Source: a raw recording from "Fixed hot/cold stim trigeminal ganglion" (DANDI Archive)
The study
Larval zebrafish are imaged by two-photon microscopy while flowing water is warmed and cooled in a fixed sequence, to study hot and cold responses in the trigeminal ganglion (somatosensory neurons of the head); the description also names the lateral hypothalamus.

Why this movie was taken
One of many recordings, with several planes per fish and a separate run for each; not chosen for what it shows, so it may be uneventful. Fish 50, 5 days old, nac -/-; Elavl3-H2B:GCaMP6s: neuronal nuclei brighten as calcium rises. 'vglut' in the file name may mean an unlisted second label. One panel, one plane (index 1) aimed at the trigeminal ganglion; neighbouring brain and ganglia may be included, and no structure is labelled. 198 frames, 0-1073 s, 5.4 s averaged each, so brief events are blurred; 0.434 µm per pixel. Contrast fixed; motion and bleaching uncorrected; tissue shifts can mimic activity. View may be rotated or mirrored. Water, main points (°C): 0 s 24.9; 79 s 19.3; 117 s 25.6; 137 s 24.6; 175 s 30.8; 196 s 29.1; 228 s 33.9; 320 s 31.8; 415 s 19.1; 498 s 18.3; 545 s 25.1; 627 s 25.6; 660 s 31.9; 736 s 32.1; 809 s 25.7; 868 s 24.6; 922 s 19.0; 971 s 18.4; 1024 s 28.9; 1053 s 25.9; 1073 s 31.5.

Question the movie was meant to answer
Does fluorescence of neurons in this plane change with water temperature and, if so, which cells and when?

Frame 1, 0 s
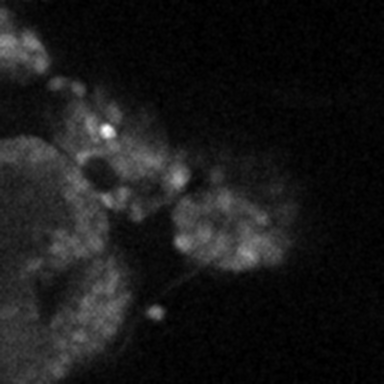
Sensory neurons of the trigeminal ganglion carry temperature, touch and chemical signals from the head skin to the hindbrain. In other work, noxious heat excites subsets of such neurons through channels such as TRPV1. TRPA1 is less certain in this species: zebrafish TRPA1 opens to both heat and cold when expressed in other cells, yet fish lacking it behave normally in both (PMC11875151). How larval fish sense cooling is less settled. Depolarisation lets calcium in, and the H2B-tethered GCaMP6s reports it in the nucleus, so signals should rise and fall over seconds and lag the firing.

The plane cuts through brain tissue, with nuclei packed around dimmer regions that are probably neuropil, and through peripheral neurons beside it. Those form a loose group against the brain edge, around a dark round gap that may be a vessel, and a compact, rounded cluster farther out. Either could be trigeminal; a neighbouring cranial ganglion, such as the anterior lateral line's, could also be included.

At 24.9 °C, before the first cooling toward 19 °C, most nuclei glow dimly and unevenly. One nucleus in the loose group is far brighter, and one at the group's outer end and a few in the rounded cluster are moderately bright. This could mean ongoing activity, high reporter expression or an unhealthy cell; one frame cannot tell. The alternating cold and warm steps will test which nuclei follow temperature.

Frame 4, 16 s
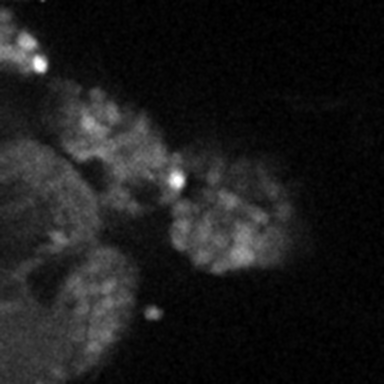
The fish's head is moving through the focal plane, so different neurons are being sampled, and this explains most of the change without any calcium response. Over 16 s the brain outline reshapes, the dark gap in the loose group shrinks, a thin fibre beneath the rounded cluster disappears, and new nuclei sharpen along the edges of both groups. Tissue does not remodel this fast; probably the larva is settling in its mount or relaxing after a movement.

The brightest nucleus of the loose group fades in steps and is barely distinct by 16 s, while the nucleus at the group's outer end and another at the tip of the tissue near the brain's edge become very bright. Calcium decay and rise could contribute, but each change runs alongside the shift, so leaving or entering the plane is the simpler reading. If the water cooled steadily, it had dropped only about 1 °C, so these changes cannot yet be called cold responses.

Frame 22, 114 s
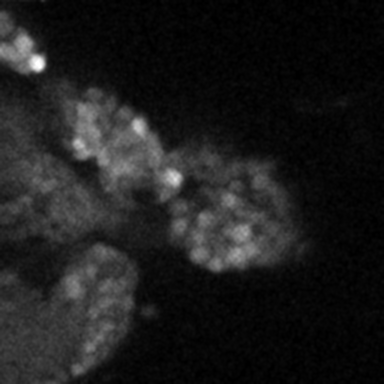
The head moves back and forth through the focal plane while the water cools to 19.3 °C and rewarms to about 25 °C, but a few neurons change in ways that movement alone does not explain. On the brain-facing side of the loose group, toward its far end, two nuclei about 15 µm apart brighten from about 27-38 s, stay bright through 76 s, near 19.6 °C, and fade by 87 s as the water rewarms. The planes at 16 and 76 s are nearly the same, yet the brighter of the two has more than doubled. Cold drive is possible; its start near 24 °C, before much cooling, leaves spontaneous firing open. A nucleus between them rises more modestly, strongest at 76 s, and one on the group's margin brightens briefly at 65 s.

By 49 s the dark gaps beside the loose group shrink, then widen again through 98 s. That reversal argues against simple settling; repeated small movements or mechanical drift are likelier. The nucleus that was brightest at the start stays dim even at 93 s, when the plane comes closest to the opening one, so its early fade was probably a falling calcium signal after all.

At 109 s, as rapid rewarming ends near 25 °C, a patch of neurons in the rounded cluster's outer, deeper part flashes for a single frame while the plane is shifting. By 114 s the plane has jumped and the nucleus on the loose group's outer flank is bright, which the jump could explain.

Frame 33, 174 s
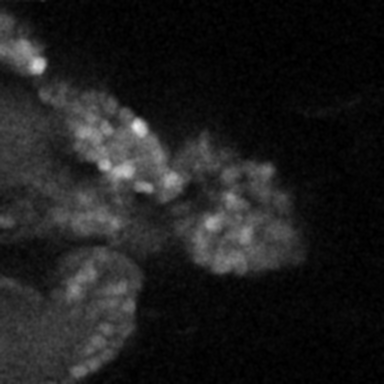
Against the continuing movement of the head, a few neurons in the loose group now show changes that focus alone explains poorly. A nucleus on its brain-facing side is very bright at 125 and 136 s, while the water sits near 25 °C after rewarming, then fades from 142 s. By 174 s a similar plane has returned, but that nucleus stays dim, so a falling calcium signal is likely. It could be a response to the preceding temperature change or spontaneous firing.

As the water warms toward 31 °C, an elongated nucleus at the group's inner edge appears by 153 s and persists through 174 s, although it was absent in the similar plane at 125-136 s. Its neighbours and one nucleus in the rounded cluster also end brighter. These are candidate warm responses, needing the next warming to repeat them.

The rounded cluster's outer, deeper patch flashes again at 158 s, near 29 °C, nearly doubling its brightness and then falling back within about 5 s, while the rest of the cluster brightens only slightly. Like the flash at 109 s it comes as the plane is moving, so a brief burst shared by neighbouring neurons and a momentary sampling of other cells both fit.

The outer-flank nucleus dims at 153 s and recovers with the plane, so its brightening during rewarming was probably focus. The outer-end nucleus does the reverse, so its earlier steady brightness reveals little about temperature.

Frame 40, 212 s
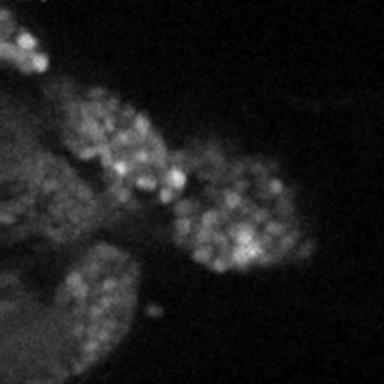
Head movement still sets which neurons are sampled, but it does not account for everything that changes. The elongated nucleus at the loose group's inner edge is dim from 180 to 191 s, bright at 196 s, brighter at 202 s, and lost at 207 s as the plane jumps. The plane barely changes from 191 to 196 s, so that return is probably a calcium rise, around the trough near 29 °C just before reheating. The loss at 207 s is better explained by focus. A warm response stays possible, but the nucleus does not simply follow temperature.

The rounded cluster brightens almost as a whole for one frame at 185 s, with its outer, deeper patch nearly doubling; the plane before and after is the same. At 207-212 s, as the water reheats from about 29 toward 34 °C, the same patch brightens strongly again while the plane shifts. With the flashes at 109 and 158 s this makes four. The 185 s event comes during slight cooling, so a shared, very brief input such as a head movement or touch fits better than graded heat drive, although other cells swept into the plane could mimic it.

An outer nucleus of the rounded cluster, near the edge away from the loose group, roughly triples in brightness by 202 s, just after the water has dipped from 30.8 to 29.1 °C, and fades by 218 s. It could be a response to that small cooling or spontaneous firing.

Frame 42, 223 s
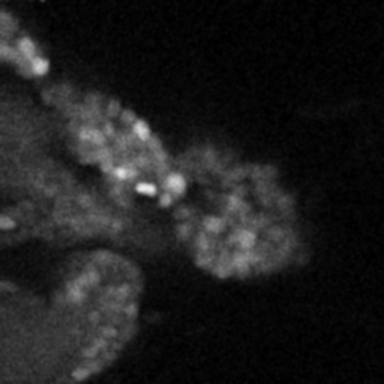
The rounded cluster's bright patch does not hold its signal as the water warms to about 33 °C, which weakens it as a candidate for sustained heat drive. It dims and smears at 218 s, and by 223 s only moderately bright nuclei remain there. The test is not clean, because the head moved again: the smearing suggests motion within the averaged frame, and the isolated cell beside the brain almost disappears as nuclei along the brain edge sharpen. A brief calcium rise that is now decaying remains possible. Heat can provoke swimming attempts in larvae, but the earlier shifts during cooling mean heat need not be the cause here.

The elongated nucleus at the loose group's inner edge is only moderately bright through 218 s, then becomes one of the brightest by 223 s. It also appeared during the previous warming, so a heat-evoked calcium rise deserves reconsideration. Its edges sharpen as the flank nucleus brightens, however, so refocusing could contribute.

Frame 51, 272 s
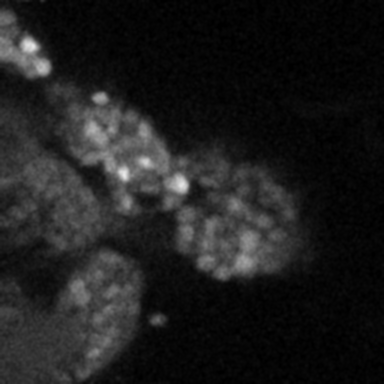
Several neurons in the loose group probably undergo calcium transients around the heat peak of 33.9 °C, but at least some are not specific to heat. On the brain-facing side, a pair of touching nuclei brightens by 229 s. A small nucleus beside them flares at 240 s and fades by 251 s, when one of the pair is brightest before falling by 256 s. The flank nucleus stays bright and similarly sharp throughout, so focus alone explains these staggered changes poorly. The pair lies where the very bright nucleus of 125-136 s lay, so probably the same cells fired equally strongly near 25 °C, which argues for spontaneous firing or a response to any recent warming rather than to a hot threshold.

The elongated nucleus dims from 229 s and disappears by 251 s. It is only faint at 256 s, though the plane again resembles that at 223 s, which supports a falling calcium signal over simple refocusing. Rapid adaptation would fit, because the water is still near 33 °C.

By 272 s the head has shifted again, bringing back the isolated cell beside the brain, so the newly bright nuclei at the loose group's margin and interior are not convincing responses.

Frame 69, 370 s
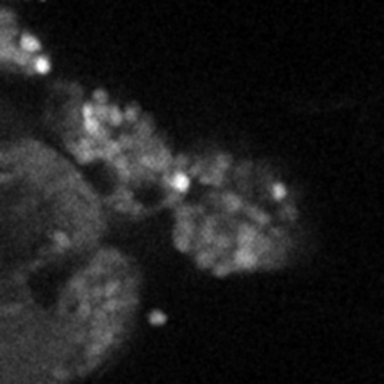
Several peripheral neurons probably undergo calcium transients here, some in steady warmth and others around the start of cooling. From 272 to 321 s the brain outline and isolated cell hold nearly still. Meanwhile, a nucleus beside the loose group's dark gap, facing the rounded cluster, is very bright by 289 s, dims at 305 s, flares at 321 s and is dim again by 338 s. A nucleus on the rounded cluster's side facing the loose group is bright from 310 to 321 s. Such bursts near 32 °C suggest warm-driven or spontaneous firing. At 294 s the rounded cluster brightens almost as a whole, by about a fifth, for a single frame in steady warm water, so its flashes do not need a change in temperature.

Two nuclei along the loose group's brain-facing side rise from 316 s, just before or as the water leaves 32 °C, and are strongest at 338 s, near 30 °C. They lie where the two bright nuclei of the first cooling lay, and were dim at 294-305 s in a similar plane. They are therefore repeating candidates for a response to cooling, although the rise starts very early in the fall.

The rounded cluster's outer nucleus that flared at 202 s climbs from about 300 s, peaks at 343 s, near 29 °C, dips and brightens again less strongly at 370 s, near 25 °C. The head shifts again by 354-370 s, opening the dark gaps, so the second rise is less secure.

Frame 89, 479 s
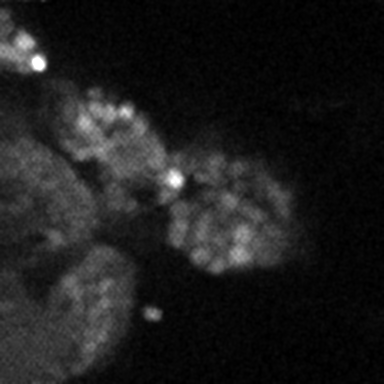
Several peripheral neurons probably fire as the water cools, with differing time courses. In the loose group, a nucleus about 5 µm from one of the brain-facing pair takes over as that pair dims: it rises sharply from 376 s, near 24 °C, stays very bright through 425 s, near 19 °C, then fades by 458 s although the water remains cold. At 98 s, in a similar plane near 23.5 °C and during rewarming, it was less than half as bright. The same position brightened more modestly at 65-82 s, late in the first cooling. A deeper neighbour rises more slowly, peaks around 414 s and is lost by 463 s. Such decay in steady cold suggests adaptation or sensitivity to falling temperature, though spontaneous firing remains possible.

A nucleus near the dark gap flares within about 10 s to its peak at 419-425 s and is mostly gone by 441 s. The plane hardly changes during its rise, so this is probably a calcium transient; it begins as cooling ends.

The rounded cluster's outer nucleus fades from 370 s and is not recovered at 441 s. The nucleus at that cluster's inner edge that fired near 32 °C at 310-321 s is bright again from 436 to 458 s in steady cold, so it is probably spontaneous. Along the loose group's outer margin a row of nuclei brightens gradually to 479 s as the gaps close, so focus may contribute.

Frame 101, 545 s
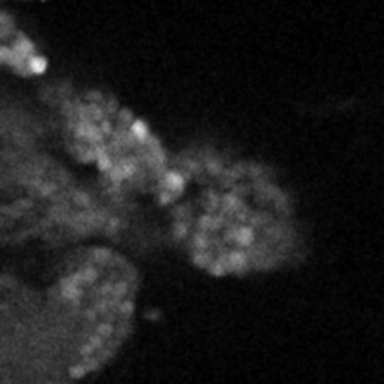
Several neurons of the loose group probably let a calcium signal decay during the steady cold, while the head shifts in depth as the water rewarms. The brain outline and isolated cell barely move from 479 to 517 s, yet the outer-margin row fades gradually, its brightest nucleus losing about half its signal. A falling calcium signal is therefore likely, perhaps late cold-related or spontaneous firing.

Farther along the same margin, toward the rounded cluster, the outer-flank nucleus strengthens from 534 s, near 24 °C, and is very bright at 545 s, near 25 °C. The plane has started to move by 528-534 s, when the isolated cell begins to dim, and this nucleus was bright in the same deeper planes at 114-136 and 163-202 s and dim in the shallower ones. Its brightening follows depth closely enough that it need not be a rewarming response. The dimming of the bright nucleus between the two groups is the opposite side of the same shift.

In the rounded cluster, an outer nucleus brightens briefly at 501 s, just as warming begins, and the neighbouring outer nucleus that peaked in the previous cooling rises weakly at 523-534 s. Both could be warming-evoked or spontaneous. No cluster-wide flash occurs during this cold and rewarming.

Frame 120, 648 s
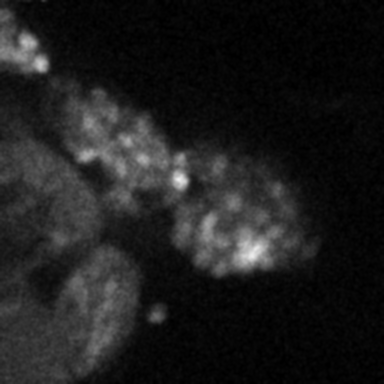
The rounded cluster's neurons flash together as the water warms. At 648 s, near 29 °C, the whole cluster is about a third brighter than a frame earlier and its outer, deeper patch more than doubles, from an ordinary level at 632-643 s. The loose group and the brain hardly brighten, so this is not a general gain in signal. The tissue is displaced in that same frame, so a burst of sensory firing with a head movement, or cells swept into the plane, could produce it. It is the sixth such flash, after those at 109, 158, 185, 212 and 294 s. All came in warming or already warm water, and none from 300 s through the cold and the 25 °C hold. That favours an indirect link with warmth, perhaps through movement, over graded heat sensing.

With the water held near 25 °C, the loose group's outer-flank nucleus stays bright through 615 s only because the plane stays put; it dims as the plane returns, and the nucleus between the groups does the reverse. An interior nucleus, probably one that fired at 240 s in hot water, flashes at 561-566 s and is gone by 577 s in a similar plane, while two nuclei at the rounded cluster's margin flare at 566-577 s. The nucleus at that cluster's inner edge fires again from 621 s, before the warming starts, to 643 s. All of these are probably spontaneous.

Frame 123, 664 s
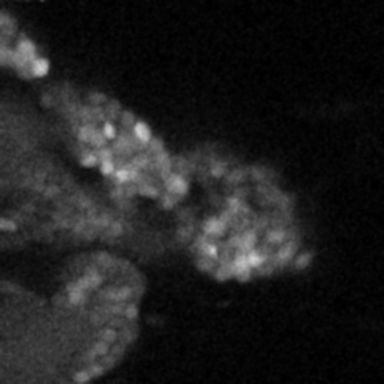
The rounded cluster's flash proves as brief as the earlier ones, and warming again carries the head to a deeper or shallower plane. The bright patch is back near its ordinary level by 654 s while the water is still warming, near 31 °C, so it does not follow temperature. At 664 s the cluster flashes again, about a quarter brighter, with separate, sharper nuclei standing out, including one near its side facing the brain. This flash coincides with a large plane jump, so focus probably shapes which nuclei appear.

By 664 s the isolated cell nearly vanishes and nuclei along the brain edge sharpen, as they did at 114, 163, 223 and 545 s around earlier warmings. Thermal expansion of the preparation or heat-provoked movement could produce this repeat. The loose group's outer-flank nucleus brightens in step with the plane, as before, so it says little about heat.

A neuron on the rounded cluster's margin flares at 654 s and fades by 664 s; it lies where one flared at 566-577 s near 25 °C, so heat is not needed to fire it. A neuron beside the bright nucleus between the groups stands out only at 659 s. It lies close to the one that burst at 289 and 321 s near 32 °C, making a brief repeat in warm water possible.

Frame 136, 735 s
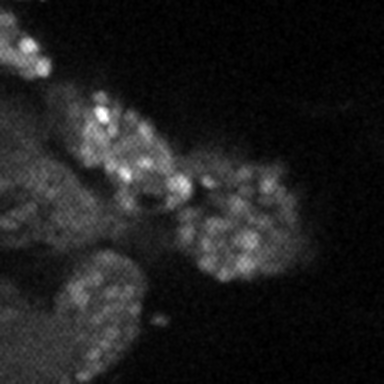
The rounded cluster keeps flashing while the water is held near 32 °C, so its firing is episodic rather than a response that adapts after warming. Its outer, deeper patch is ordinary at 675 s, then jumps for single frames at 681, 708 and 730 s, by roughly 40-60%, with the rest of the cluster brightening less. The plane at 708 s is close to those before and after, which makes pure refocusing less likely there. Of the ten flashes so far, nine came in water above 28 °C and one at the end of the first rewarming. Heat-provoked movements that stir touch or flow receptors are one guess; neither movement nor receptor type is measured here.

In the loose group, the outer-flank nucleus stays very bright through 697 s and dims by 735 s along with the drifting plane, so its fading need not be adaptation. The elongated inner-edge nucleus reappears strongly at 719-724 s in steady warm water, before the main drift, which suggests a calcium transient. It was in view only faintly at 675-714 s. A second nucleus beside it, facing the rounded cluster, flashes at 724 s, as it may have done at 659 s.

A neuron near the group's far end peaks at 735 s, from about half that level at 730 s. A calcium transient is likely, without a new temperature step.

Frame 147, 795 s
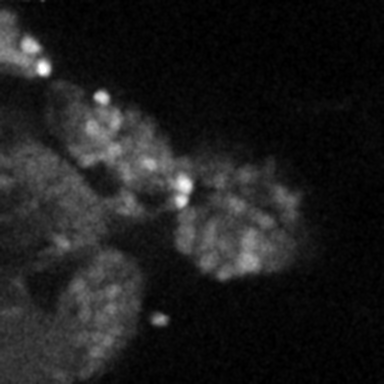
Several peripheral neurons probably fire in turn as the water cools from 32 to about 27 °C, and one of them repeats an earlier response to cooling. The rounded cluster's outer nucleus climbs from about 757 s, peaks at 779 s, near 29 °C, and dims by 795 s. It peaked at almost the same temperature, at 343 s, during the previous long cooling and flared after the small dip at 202 s, so falling temperature is a reasonable candidate cause. On the loose group's brain-facing side, one of the two nuclei that brightened at 338 s flares more briefly at 768 s, again near 30 °C; its partner does not.

The loose group's far-end nucleus fades by 741 s. A nucleus at that end's very tip flares at 746 s, near 31 °C, dims by 757 s and is bright again from 768 to 795 s. Repeated firing could produce this, though the head drifts late, sharpening the isolated cell and opening the brain-side gap.

The elongated inner-edge nucleus flashes once more at 757 s and drops by 763 s in a nearly constant plane, so a brief transient is likely; it comes in warm water, near 31 °C, but during cooling, not warming. Between the groups, a nucleus beside the bright one rises from 779 s and is strongest at 795 s: a candidate cooling response if it persists. The rounded cluster shows no further flash as the water cools.

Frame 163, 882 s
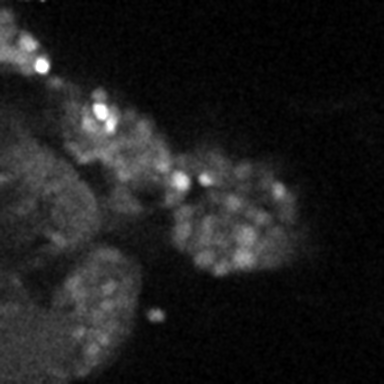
Several peripheral neurons probably fire in turn while the water holds near 25 °C and then starts cooling. The isolated cell beside the brain stays visible and the gaps change little, so focus is a weaker explanation than before. The neuron between the groups that flared at 795 s flares again at 806 s, is dim by 817 s and fires once more at 850 s in steady water, so it is not a cooling candidate. The one at the loose group's tip is dim by 812 s.

An interior nucleus of the loose group flares at 822-833 s, one of the strongest transients in this stretch, with the water near 25 °C and the plane steady. The neuron on the rounded cluster's side facing the loose group is absent at 844 s but bright from 855 to 882 s. It has already fired in warm, cold and 25 °C water, and here it switches on before the faster cooling. Both are probably spontaneous.

Near the loose group's far end, one neuron brightens by 866 s, also slightly early, and its neighbour becomes very bright only by 882 s, near 23 °C. That neighbour, and the rounded cluster's outer nucleus that brightens at 882 s, are better cooling candidates. The outer nucleus lies where one peaked at 343 and 779 s, both in falling temperature, which strengthens its case.

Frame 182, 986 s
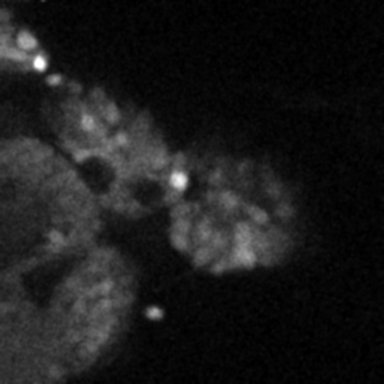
Neurons near the loose group's far end carry calcium signals through this cooling, and two of them lie where cells brightened in earlier coolings. On the brain-facing side, a nucleus that was very bright at 381-436 s is strongest here around 899-910 s, near 21 °C, then declines slowly in the steady cold. About 5 µm away, a second nucleus stays dim until 937 s, is bright from 948 to 970 s, near 18.5 °C, and fades within about 15 s as the water rewarms to about 21 °C. It occupies the position of one of the nuclei bright at 27-82 and 316-392 s. At 910 s, in a nearly identical plane, it was three times dimmer, so calcium rather than focus brightened it. It fires in the cold but missed the fall itself, so its temperature link is looser. On the other side, a third nucleus stays moderately bright through 970 s.

The rounded cluster's outer nucleus peaks at 888 s, near 22.5 °C, and fades by 904 s while cooling continues, again briefly and during a fall. The brightest far-end neuron of 882 s is lost by 893 s, when the tip nucleus flashes for one frame. The nucleus between the gap and the rounded cluster flares at 959 s in steady cold. The rounded cluster's neuron facing the loose group fades gradually until 970 s, resembling slow calcium decay after spontaneous firing.

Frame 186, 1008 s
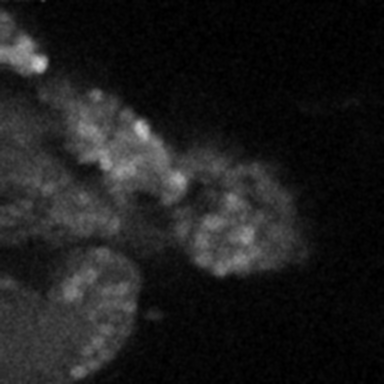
The larva's head shifts in depth again as the water rewarms from about 21 to 28.5 °C, and this dominates what the neurons appear to do. After little change through 997 s, the isolated cell nearly vanishes by 1008 s, the dark gaps close up and nuclei along the brain edge sharpen. A similar shift came with rewarming at 223, 545 and 664 s, which strengthens the link to temperature, through thermal expansion or provoked movement.

The neuron on the loose group's outer flank, the one bright at 545 and 664 s, begins to stand out at 1002 s and is bright by 1008 s. It brightens at the same point of every such shift and dims whenever the plane returns, so focus is enough to explain it and no warming-evoked calcium need be assumed.

An interior nucleus peaks slightly at 991 s and is lost by 997 s, before the main shift, so a brief transient is possible. The rounded cluster's outer, deeper patch does not flash in this rewarming.

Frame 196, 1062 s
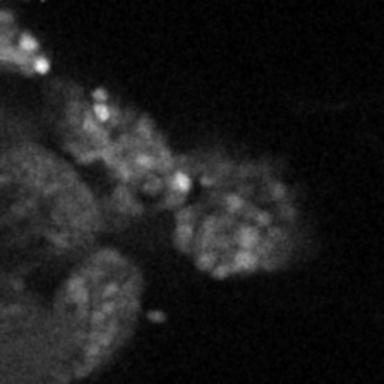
A neuron at the loose group's inner edge probably responds to warming here. Its elongated nucleus is absent at 1008 s, bright by 1013-1024 s as the water reaches 28.9 °C, then fades through 1046 s as it cools back toward 26 °C, while brain outline and neighbours hold nearly still. It lies where the elongated nucleus lay at 153-174, 196-223, 719-724 and 757 s, always in water of 28 °C or more, and it was absent or faint in comparable planes near 25 °C at 125-136 and 545-620 s. It brightens again at 1051 s, near 26 °C, just before warming resumes, so warmth is not its only trigger; spontaneous firing could contribute.

The rounded cluster's outer nucleus also brightens at 1051-1057 s, at the end of the fall from 28.9 to 25.9 °C. It flared around falls in temperature at 202, 343-370, 779 and 888 s as well, though not during the first cooling, so it remains a repeatable candidate for detecting falling temperature.

The loose group's outer-flank nucleus stays bright throughout, as the steady plane predicts. By 1062 s, near 27.5 °C, the head has shifted sharply: the isolated cell returns and the gaps reopen. The loss of both nuclei and the bright far-end pair are therefore not interpretable as calcium.

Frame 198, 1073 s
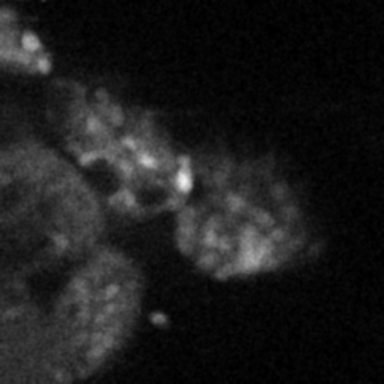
The rounded cluster flashes once more as the water warms, for at least the eleventh time. Two moderately bright nuclei in its outer, deeper part at 1062 s give way to a broad bright patch at 1068 s, near 29.5 °C, which is slightly dimmer and more diffuse at 1073 s, near 31.5 °C. The whole cluster is almost a fifth brighter than a frame earlier. All but the first of these flashes, at 109 s, came in water above 28 °C, and those before this one were gone or much reduced within a frame or two even while the water stayed hot. Brief shared activity tied to warm water or to movement in it fits better than graded heat sensing. The head also moves: the isolated cell smears at 1068 s, the dark gaps widen and the nucleus inside one disappears, so cells newly brought into the plane may contribute.

The bright far-end nucleus drops out by 1068 s with this shift, so its brightness at 1062 s was probably mostly focus. An interior loose-group nucleus is brighter at 1073 s than at 1068 s in a similar plane, possibly a warm response, but the recording ends before it can be tested.

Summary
Trigeminal sensory neurons carry temperature signals from head skin to the hindbrain. Firing admits calcium, which nuclear GCaMP6s reports over seconds. Here a loose group and a rounded cluster of peripheral neurons lay beside the brain; neither can be assigned to the trigeminal ganglion with certainty. Their dim baseline was broken by transients in scattered neurons, often lasting tens of seconds, while the head repeatedly moved through the plane in step with the thermal sequence. Some cells repeated. A loose-group inner-edge neuron brightened in water of 28 °C or more at 153-174, 196-223, 719-724, 757 and 1013-1024 s. A brain-facing neuron of the loose group rose in each long cooling, weakly at 65-82 s, strongly at 381-436 s and moderately at 899-910 s, and faded in steady cold. Its neighbour was bright at 27-82, 316-392 and 942-970 s. An outer neuron of the rounded cluster flared around falling temperature at 202, 343-370, 779, 888 and 1051 s, but not in the first cooling. The rounded cluster also flashed almost as a whole, for about 5 s, at least eleven times. Other neurons fired in steady warm, cold or 25 °C water, probably spontaneously.

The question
The movie answers partly: fluorescence changes in several neurons beyond what depth explains, but temperature as the cause is not proven. The best cooling candidates are the brain-facing neuron that rose in all three long coolings and the rounded cluster's outer neuron; with so few temperature cycles and many cells to choose from, the first is only modestly better than chance and the second borderline. The brain-facing neighbour repeated in cool or cooling water but at inconsistent points. The inner-edge neuron is the best warm candidate: in similar planes it was nearly absent below 26 °C and intermittently bright above it, though it also rose around 26 °C at 626 and 1051 s. The loose group's outer-flank neuron and the bright neuron between the groups are not candidates, because both follow the plane. The rounded cluster's patch flashes rather than following heat.

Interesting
1. The head shifted similarly in depth after each warming (for example 114, 163, 223, 545, 664 and 1008 s) and returned slowly. In two other larvae the main change in the image also tracked recent warming. Thermal expansion of the preparation or heat-provoked movement could cause this. I am confident of the recurrence, not of the cause. Fast volumes with a calcium-insensitive label, in paralysed and fixed larvae, would separate them.

2. Ten of the eleven cluster-wide flashes came in water above 28 °C, which filled only about a third of the recording, and several coincided with tissue displacement. They could be sensory bursts during movement or cells swept into the plane. In a second larva a similar group of neurons flashed together in water of about 19 to 27 °C, and in a third no clear flash appeared, so heat is not required. Tail tracking and touch or flow stimuli at constant temperature would test it.

3. Neighbouring neurons fired at different times in steady water, as at 289-321, 561-577, 828 and 855 s. This could be ongoing sensory activity or a response to flow or movement. I am fairly confident that several of these are calcium, because the plane held still. Constant-temperature recordings with flow on and off would test it.

